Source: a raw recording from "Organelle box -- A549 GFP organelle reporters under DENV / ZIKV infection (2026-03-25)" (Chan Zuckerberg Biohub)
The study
Live human lung adenocarcinoma A549 cells, each well carrying one GFP-tagged organelle marker, were imaged in 3D every 6 h on a spinning-disk confocal under Dengue infection, Zika infection or no infection (two control wells). For this marker there are 6 Dengue, 8 Zika and 15 uninfected fields.

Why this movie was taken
It is one field of the Zika well (D3) in a routine collection, not chosen for what it shows. Left: GFP-tagged ACTB, a marker for the actin cytoskeleton, as a maximum projection that may not span the cells' whole depth (gamma 0.7; brightest parts can saturate). Right: label-free phase of the same field, one plane. Scale 0.353 µm per pixel. Only 4 frames, at 0, 6, 12 and 18 h after the first; filming began a few hours after virus was added, exact delay and dose not given. No channel reports which cells are infected. Cells can move, divide or detach unseen between frames. No correction for bleaching, drift or focus was added. Fields of one well may overlap and are not independent replicates.

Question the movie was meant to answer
Over 18 h in a Zika-exposed well, do the ACTB signal and the shape, number or arrangement of the cells change, and how does this compare with the uninfected and Dengue wells?

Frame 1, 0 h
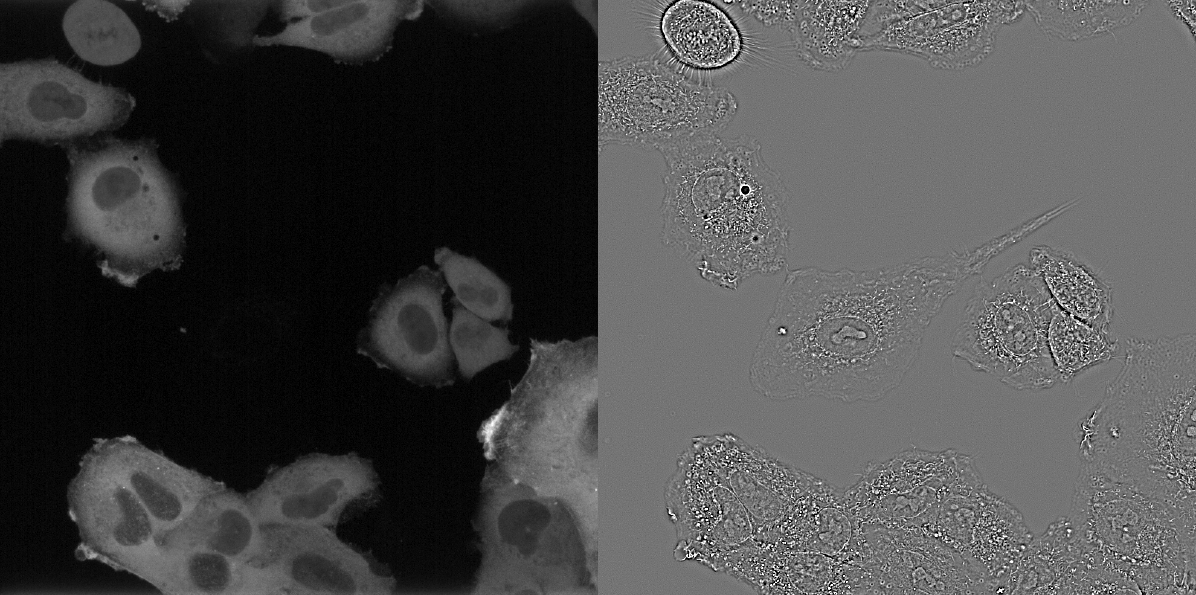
These A549 lung epithelial cells carry GFP-tagged beta-actin, which cycles between soluble monomer and filaments. Filament assembly under the membrane pushes out lamellipodia and ruffles, while cortical and contractile actin sets cell shape, adhesion and division. Zika virus enters such cells and replicates on remodelled ER membranes; in other work, flavivirus infection rearranges the cytoskeleton and can kill cells. The experiment asks whether actin, cell shape or cell number changes over 18 h, though nothing here identifies which cells are infected.

At this point the cells look healthy, spread and sparse, grouped in small islands with open space to move into. Much of the ACTB signal is diffuse in the cytoplasm and weaker in nuclei, consistent with a large soluble pool that can hide fine filaments. Actin concentrates in ruffles at free edges, most strongly in the large cell beside the three-cell cluster, where fine fibres run back from the margin. One cell has rounded up on retraction fibres, with a dark central band where chromosomes exclude ACTB, so it is probably in metaphase. The two small cells of the cluster may be recent daughters. A well-spread, long-tailed cell visible in phase has almost no GFP, so expression is uneven and ACTB alone would undercount cells.

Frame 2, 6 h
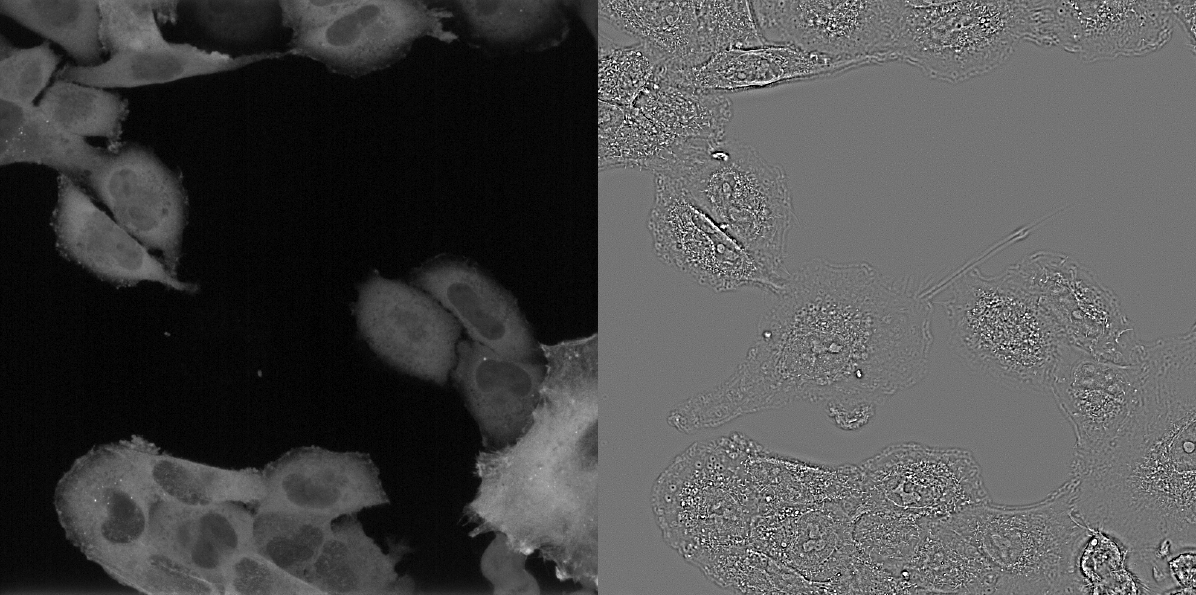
The cells are still growing and migrating, with no field-wide collapse of the actin cytoskeleton. The rounded cell has gone and flat cells occupy its area, so it probably divided and respread. Below it, two cells now lie along a straight seam where one stood, probably daughters of an unseen division. The two small cells of the cluster have enlarged and flattened, which fits the suggestion that they were recent daughters. Their larger neighbour has lost its thin ruffled margin and its nucleus stands out less from the cytoplasm; it may be thickening or entering mitosis.

The ACTB-bright cell has exchanged its concentrated ruffle for spiky protrusions and now touches the cluster. The GFP-poor cell has thinned its old tail and extended a broad process the opposite way, apparently repolarising. Near the bright cell, compact, highly refractile cells have appeared. They could be dying, dividing or loosely attached, so they do not establish a Zika effect.

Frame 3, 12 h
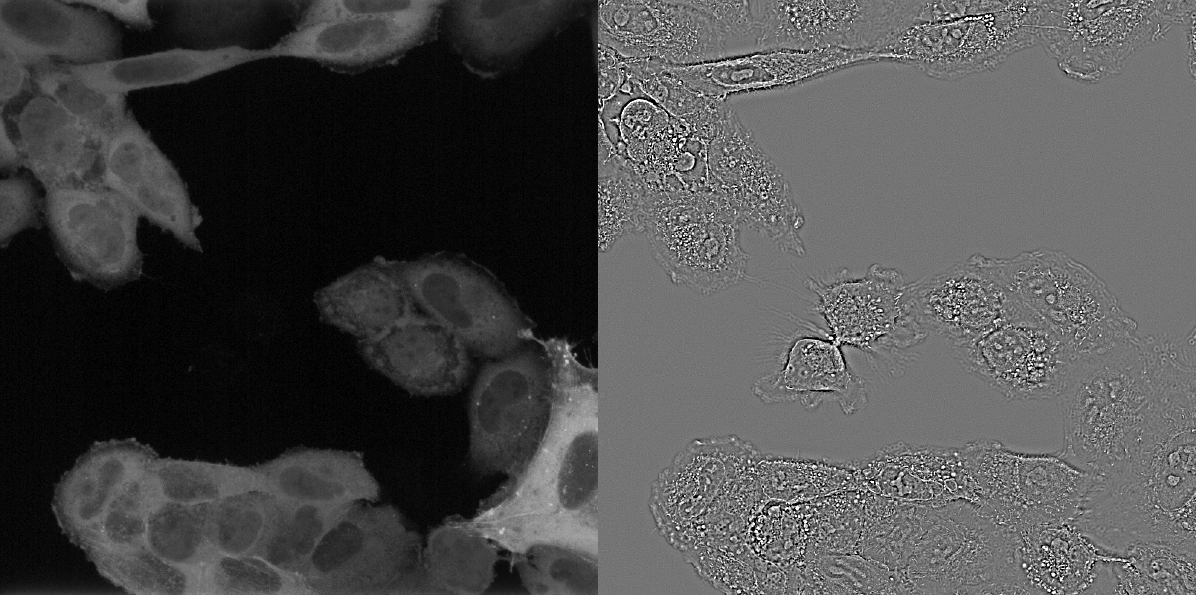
The cells are still dividing, so this Zika-exposed field has not stopped proliferating. Two smaller cells have replaced the cluster's thickened cell, which supports the earlier suggestion that it was nearing mitosis. Where the GFP-poor cell was, two compact cells meet at a narrow point, with retraction fibres around them. They are probably daughters late in cytokinesis or respreading, both still nearly invisible by ACTB. The refractile cells near the bright cell now appear as flatter cells linked by a thin tether, favouring division over death.

The ACTB-bright cell has traded its spiky margin for smooth, concave edges between actin-rich corners. This is typical of cortical tension pulling between adhesions, so it probably reflects contraction with less protrusion.

Some cells now look abnormal inside. In the upper-left island, one cell's nucleus and granular cytoplasm have drawn into a rounded, sharply outlined body, with clear pockets around it crossed by thin strands. ACTB in the pockets is roughly half that of the central body but far above the bare substrate, so these are probably fluid-filled spaces within or between cells rather than holes through the layer. The two new cluster cells have a milder version: mottled, ACTB-poor patches separate the centre from an ACTB-rich rim, which could be vacuoles or ruffles during respreading. Zika induces ER-derived vacuoles in other cells (reviewed in PMC6971992), but a cell inside another could also explain the island, and nothing here marks infection.

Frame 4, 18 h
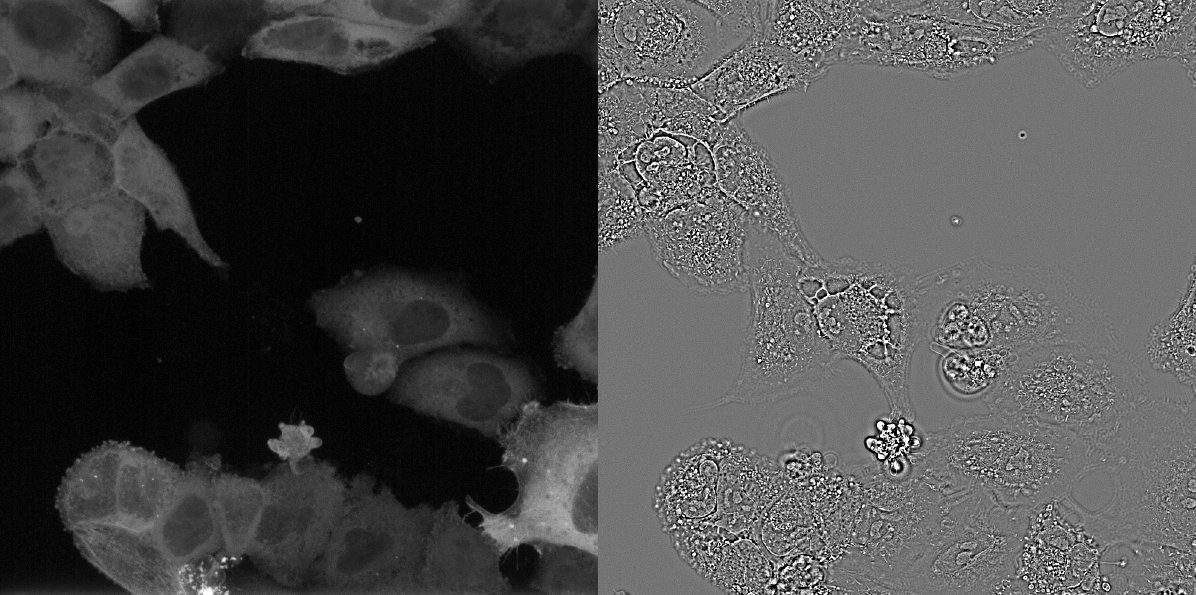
Some cells are now dying while most neighbours stay attached and spread. Above the lower island, a shrunken ACTB-positive body is covered in rounded blebs, typical of apoptosis, in which actomyosin contraction drives the membrane outward. It lies beside the place where a sharp-cornered cell of the island stood at 12 h and a dimmer, ragged-edged cell now lies, so it may be that cell. Refractile debris with bright ACTB spots at the island's lower edge is probably another dying cell.

In the cluster, both new cells are gone. Two compact, granular bodies about 19 µm across, one clearly ACTB-positive and one barely so, lie against the surviving neighbours. They are probably those cells' remains, perhaps partly engulfed. The upper survivor has spread into the vacated space, as epithelial cells do to close a gap.

The GFP-poor pair has respread, supporting division, but one cell now holds large clear compartments around its central cytoplasm, divided by thin septa, while its sister shows none. It matches the upper-left cell, where similar spaces persist, and it shows no second cell enclosing it, so vacuolation now looks likelier than one cell inside another. A cell at the top has also gained ACTB-poor compartments beside its nucleus.

The free area is hardly shrinking now: cells cover about 60% of the field, against 59% at 12 h. Survivors keep their actin, with fibres clear in the lower island and thin filaments along the bright cell's edge toward the cluster. These changes fit late Zika damage, but stress or ordinary turnover could contribute.

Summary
A549 cells use actin assembly to spread and crawl, and cortical actomyosin to round up, divide and hold their shape. At 0 h, sparse, spread cells carried diffuse ACTB with ruffles at free edges, and one cell was probably in metaphase. By 6 h that cell had gone, and paired flat cells suggested recent divisions. The ACTB-bright cell exchanged its ruffle for spikes, then by 12 h for concave, probably tension-bearing edges. Also by 12 h, the cluster's thickened cell had given way to two smaller ones with mottled, ACTB-poor patches inside the rim, the GFP-poor cell to a probable dividing pair, and a cell in the upper-left island had clear pockets around its central body.

At 18 h, damage overlaid growth. One cell had blebbed, as in apoptosis, bright debris lay on the lower island, and the two new cluster cells were probably reduced to compact remains. Clear compartments now occupied more cells. Most cells nevertheless stayed attached, with cortical actin and some stress fibres.

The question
Yes within the field, and the difference from controls is suggestive. ACTB rearranged cell by cell rather than collapsing, and ACTB-poor compartments appeared in some cells from 12 h. Cells covered 49, 56, 59 and 60% of the field at 0, 6, 12 and 18 h, so expansion nearly stalled. In one field from each uninfected well, coverage rose from 51 to 92% and from 47 to 69%, with no blebbed cells or large clear compartments evident at 18 h, though one held a refractile body for most of the series. One Dengue field went from 65 to 92%, with one cell full of round vesicles at 18 h. Two other Zika fields went from 50 to 60% and 54 to 72%, and both showed shrunken, granular or blebbed cells and ACTB-poor or clear compartments. The damage therefore recurs in the Zika well and is rare or absent in the comparison fields. It remains an association: there is one Zika well, few fields were compared, starting densities differ and infected cells are unmarked. Cell number was not counted reliably, because cells cross the field's edges.

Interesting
1. Damage may favour cells that recently divided. Both new cluster cells were lost, and one of the GFP-poor pair became vacuolated while its sister did not, yet the pair seen at 6 h in the upper-left group survived. In neural progenitors, Zika infection raises the frequency of abnormal mitoses and of progeny death after division (PMC5180086). Confidence is low; track lineages at 10-minute intervals with an infection reporter and uninfected controls.

2. Clear compartments spread between 12 and 18 h and surround a compact central cytoplasm. They may be swollen ER, as in Zika-induced paraptosis-like death (PMC6971992, PMC7508361), while the blebbed body looks apoptotic, so two death routes could coexist. A549 cells with intact RIG-I resisted Zika-induced death for days at low dose (PMC7349056), so dose or strain may matter. I am moderately confident of vacuolation, not of its cause. Test with ER and endosome markers, a membrane dye, caspase reporters and viral envelope staining.

3. The compact bodies lie against surviving neighbours at 18 h, perhaps being engulfed. Epithelial clearance could limit or transfer virus. Confidence is low; test with 3D membrane imaging, a pH-sensitive label on dying cells and viral RNA detection.

